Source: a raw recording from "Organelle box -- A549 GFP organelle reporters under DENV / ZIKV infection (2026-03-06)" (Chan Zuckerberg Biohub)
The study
Live human lung adenocarcinoma cells (A549), each well carrying one GFP-tagged organelle marker, were imaged in 3D every 6 h in two uninfected control wells, a Dengue virus well and a Zika virus well.

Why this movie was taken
It is one of 8 fields of the Zika well (D1) with the MAP4 marker; the collection allows organelles and cell shape to be compared between infected and uninfected wells. It was not chosen for any event and may be uneventful. Left panel: GFP-tagged MAP4, a microtubule marker, as the archive's maximum projection, which may not span the whole cell depth (gamma 0.7, fixed contrast, brightest parts can saturate). Right panel: label-free phase reconstructed from brightfield, one plane, same field. Scale 0.353 µm per pixel. Only 4 frames, at 0, 6, 12 and 18 h after the first; filming began a few hours after virus was added, exact delay and dose not given. No channel shows which cells are infected. Cells may move, divide or detach unseen between frames. Bleaching, drift and focus are uncorrected.

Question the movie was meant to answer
Do the microtubule marker's pattern and brightness, and cell shape, number or arrangement, change over 18 h in a Zika-exposed well, and if so, how does this compare with control wells?

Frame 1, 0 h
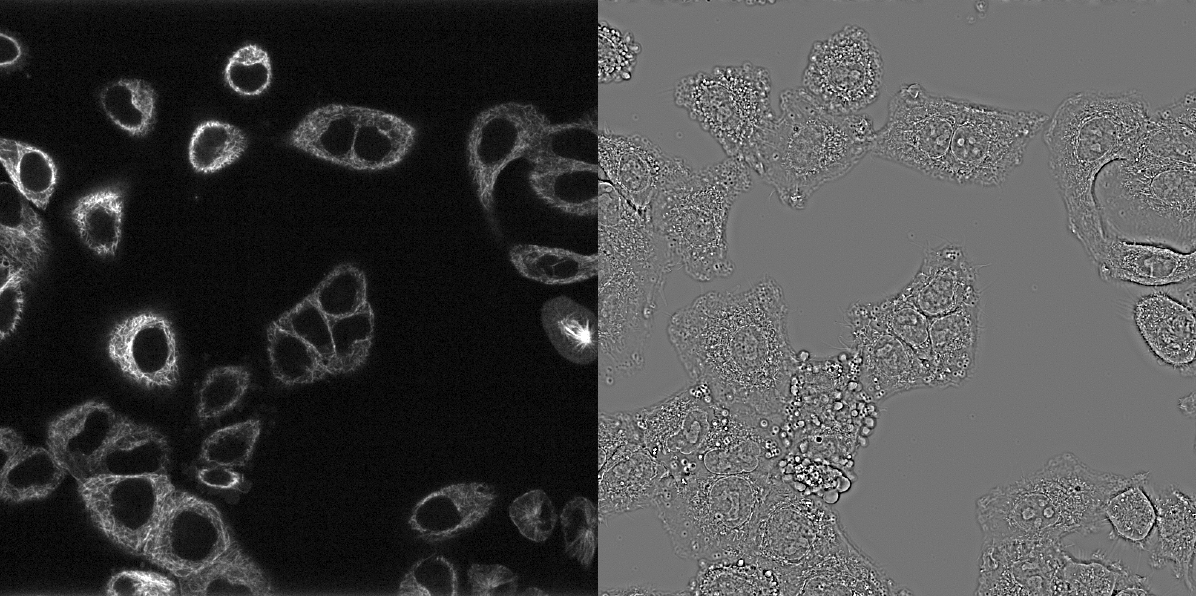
MAP4 binds along microtubules and stabilises them, so the GFP tag reports the network that spaces organelles, carries vesicles and, in division, builds the spindle. Zika is an RNA virus that copies itself on remodelled ER membranes. In A549 and other cells, these membranes gather beside the nucleus at the centrosome, and microtubules and vimentin form a cage around them by about a day after infection (PMC13288479). The experiment asks whether such changes, or cell loss, develop here over 18 h.

Most cells are in interphase, spread in loose islands with open substrate between them. Their MAP4 forms fine, intact filament meshes that exclude the nucleus and are densest around it. The labelled area is only about half the area cells cover in phase, probably because the projection misses the thin, flat margins, so a lack of peripheral microtubules cannot be inferred. Cells differ in brightness, which could reflect tag expression or thickness. One cell near the right edge has an intense starburst over diffuse signal, probably a mitotic spindle.

A few cells have indented nuclei beside dense MAP4. Uninfected wells hold such nuclei at the same stage, so ordinary centrosome-centred crowding is explanation enough. Below the central group, heavily blebbed material overlies three small MAP4 profiles. Two are dim but keep filament networks; the third is a small, bright ring with a diffuse halo beneath the densest blebs, and is probably a dying cell. The cause is unknown, and infection cannot be assigned to any cell.

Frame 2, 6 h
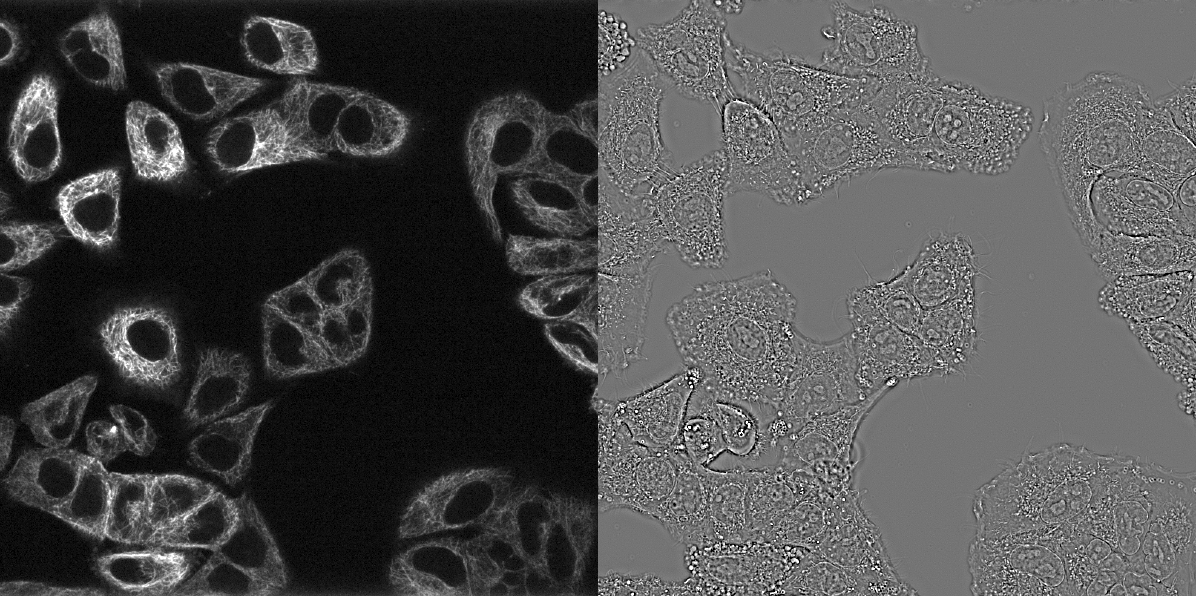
The cells have spread and closed ranks rather than collapsed, covering about 67% of the field against 57% before. The upper cells now form a continuous band, and the lower-right cells a compact island, as expected of healthy A549 cells migrating and dividing. The spindle-bearing cell is gone, and two slender interphase cells lie near its place, probably its daughters. At lower left, two small rounded neighbours, one with a bright MAP4 spot, may also be a recently divided pair, though rounding from stress is possible.

MAP4 filaments reach farther from the nucleus in many cells: the labelled area grows by about half, while brightness within it rises only about a tenth. Uninfected wells show a similar expansion over these hours, so it is not a response to virus; settling, spreading or a shifted imaging depth could produce it. MAP4 now also crosses parts of some nuclei in the central group, as filaments lying over or in folds of a nucleus would. No consistent perinuclear cage has appeared; indented nuclei remain a minority.

The blebbed material has mostly gone. The two dim cells beneath it have enlarged, intact networks, so they were viable, but the small bright ring-like profile has vanished, so at least one cell probably died or detached there.

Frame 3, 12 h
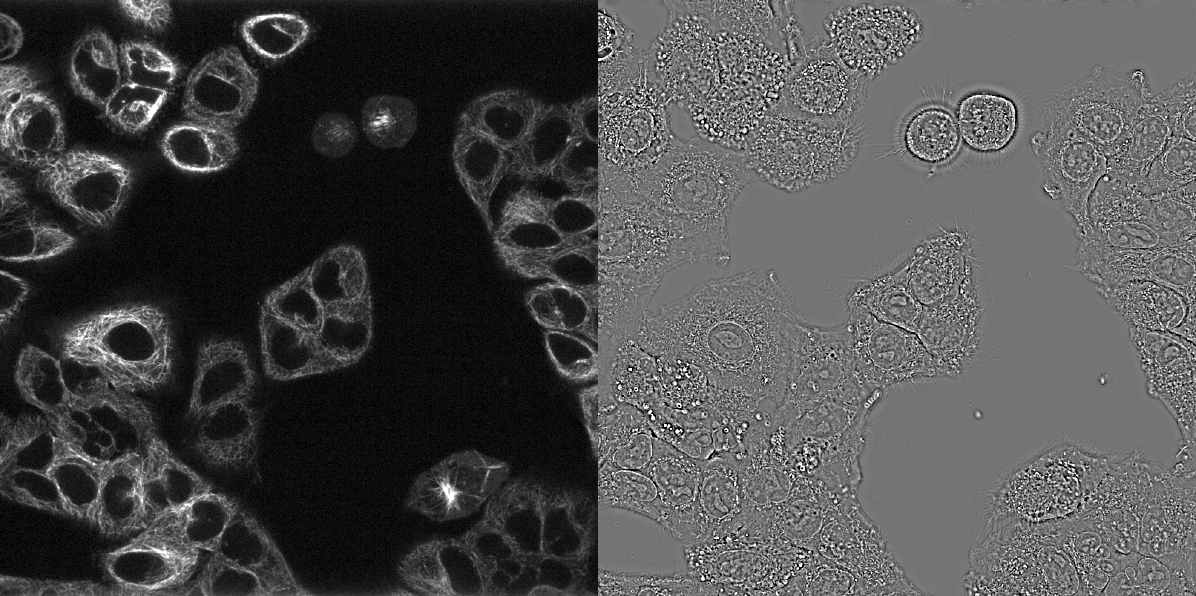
The cells now diverge: most keep fine interphase meshes, while a few reorganise their microtubules. The upper band has broken up. Two round cells, about 16 and 19 µm across, sit where the joined pair at its tip lay, and are probably that pair, though tracking over 6 h is uncertain. Both have lost their interphase mesh and hold a central array of short MAP4 filaments over diffuse signal, strong in one and faint in the other, so both are probably in mitosis together, as sister cells often are. Beside the lower-right island, another cell has an intense aster over diffuse MAP4, a few stray peripheral bundles and no nuclear outline in phase. Uninfected wells contain similar asters in cells that are only partly rounded, so early mitosis in a flat cell is the likeliest reading; abnormal centrosomal focusing is not excluded.

In the upper-left cluster, some cells now have thick, curled MAP4 bundles around dark spaces, and nearby cells, with two at the edge of the right island, carry bright rims around the nucleus. Phase shows granular, vesicle-rich cytoplasm in the upper-left cluster. This is the best candidate yet for virus-driven remodelling, but crowding, rounding or stress could also produce it.

In the central group, MAP4 still crosses parts of some nuclei, most clearly in the uppermost cell, so that overlap was not a passing effect at 6 h.

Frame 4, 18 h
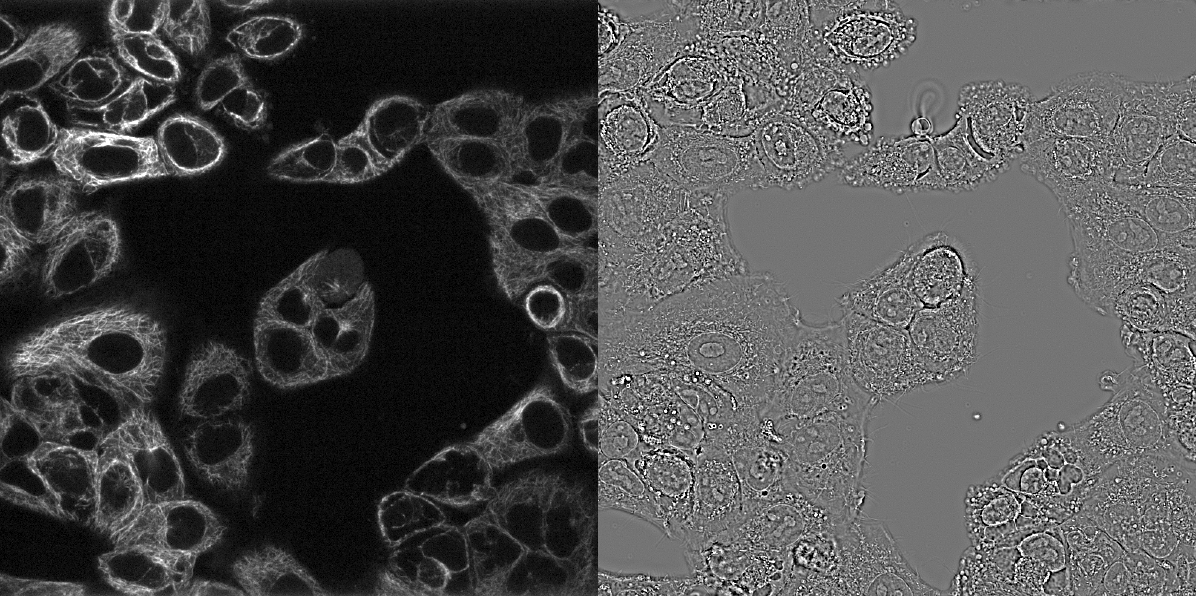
The split between cells widens. Many, including the large cell at left centre, keep fine meshes, but more now draw MAP4 into smooth rims with sparse interiors. In the clearest upper-left example the rim does not follow the cell edge: it forms a closed ring about 20 µm across, well inside the cytoplasm, holding the nucleus and a finely granular, MAP4-poor compartment beside it. That is the arrangement described in Zika-infected A549 cells, where a microtubule cage surrounds the nucleus and a viral membrane cluster at the centrosome (PMC13288479). Rims have spread through the upper-left cluster and appear in a small ring-like cell at the right island's edge and in cells of the lower-right island, where one cell holds several large, pale lobes that exclude MAP4, either swollen vacuoles or extra nuclear lobes. Crowding, thickening or stress could contribute.

Division continues. The round pair has been replaced by spread interphase cells with at least three nuclei, bridging to the right island, which argues against detachment. Rim-bearing, lobed cells now occupy the place of the aster-bearing cell, but its fate is unresolved. One central-group cell has rounded to about 19 µm; its MAP4 is dim and diffuse except for a faint focus of short radiating filaments, probably a spindle being built.

No mass cell loss occurs. Comparable fields from two uninfected wells keep fine meshes at this time and show no such rings, so infection is the leading explanation for the rims, although no infected cell is marked.

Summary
MAP4 binds and stabilises microtubules, which space organelles in interphase and build the spindle in mitosis. Zika copies itself on remodelled ER, and in A549 and other cells the cytoskeleton forms a cage around those sites (PMC13288479).

At 0 h, loose islands of A549 cells mostly held fine interphase meshes, and one cell had a probable spindle. By 6 h the cells had spread and closed ranks, with more extensive networks, while one cell under blebbed material had probably died. By 12 h the upper band had broken up, two neighbouring cells had rounded, both with spindle-like arrays, and another held an intense aster. Thick, curled bundles and bright perinuclear rims appeared in the upper-left cluster. By 18 h rim-like MAP4 had spread there and was present in some right-hand and lower-right cells, one with large pale lobes, while many cells kept ordinary meshes. The round pair's site held spread interphase cells, and a central cell had rounded around a faint, probable spindle. Division continued, and mass cell loss did not occur. Virus-driven caging or displacement of microtubules is the leading explanation for the rims, but crowding, stress or changing cell height could contribute.

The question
Yes, in a subset of cells. Fine meshes dominate at 0 and 6 h; bundles and rims emerge at 12 h and become commoner at 18 h. Cell cover rises from about 57% to 75% of the field, some cells round for division, and large pale lobes are prominent in the lower-right island at 18 h. Cell number probably rises, though migration across the field edges prevents a firm count.

Three fields from two uninfected wells show which changes are ordinary. Their cover rises as much (50 to 69%, 53 to 72% and 73 to 88%), and their labelled area also expands sharply between 0 and 6 h, so spreading and the early gain in MAP4 are not viral effects; focus and tag level remain unseparated. Indented nuclei, mitotic asters and granular cells occur there too. The rims do not: control cells keep broad meshes at 18 h. The share of labelled area lying in thin strands rises from 6 to 18 h in this field (15 to 20%) and in two others of the Zika well (8 to 16% and 23 to 34%), but stays level or falls slightly in the controls (17 to 16%, 11 to 9% and 14 to 12%). This is one Zika well, its fields are not independent replicates, and infected cells are unmarked, so the link to infection is likely but not proven.

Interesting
1. In the clearest rim, an upper-left cell at 18 h, a closed MAP4 ring about 20 µm across holds the nucleus and a finely granular compartment beside it, inside a wider cytoplasm. This matches the microtubule cage reported around the nucleus and viral membranes in Zika-infected A549 cells (PMC13288479). I am confident of the geometry and moderately confident of the cause. Staining for double-stranded RNA and vimentin after filming, with mock wells matched for density, would test it.

2. The large left-centre cell persists throughout; by 18 h its nucleus sits to one side and long, curved microtubules fan away from it. This may be migratory polarisation, or simply spreading against neighbours. I am confident of the asymmetry, not its purpose. Imaging every few minutes with Golgi and centrosome markers would test it.

3. The 12 h aster lies in a partly rounded cell with otherwise diffuse MAP4, and at 18 h its place is held by rim-bearing cells, one with several pale lobes. Uninfected wells show similar asters, so ordinary mitosis in a flat cell is likeliest. In HeLa and some other cells Zika adds centrosome-like foci and can cause multipolar spindles (PMC5303270), so a failed division leaving a lobed nucleus is a speculative alternative to vacuoles. Confidence is low because the cell's fate was missed. Faster imaging with DNA and centrosome labels, then viral staining, would resolve it.

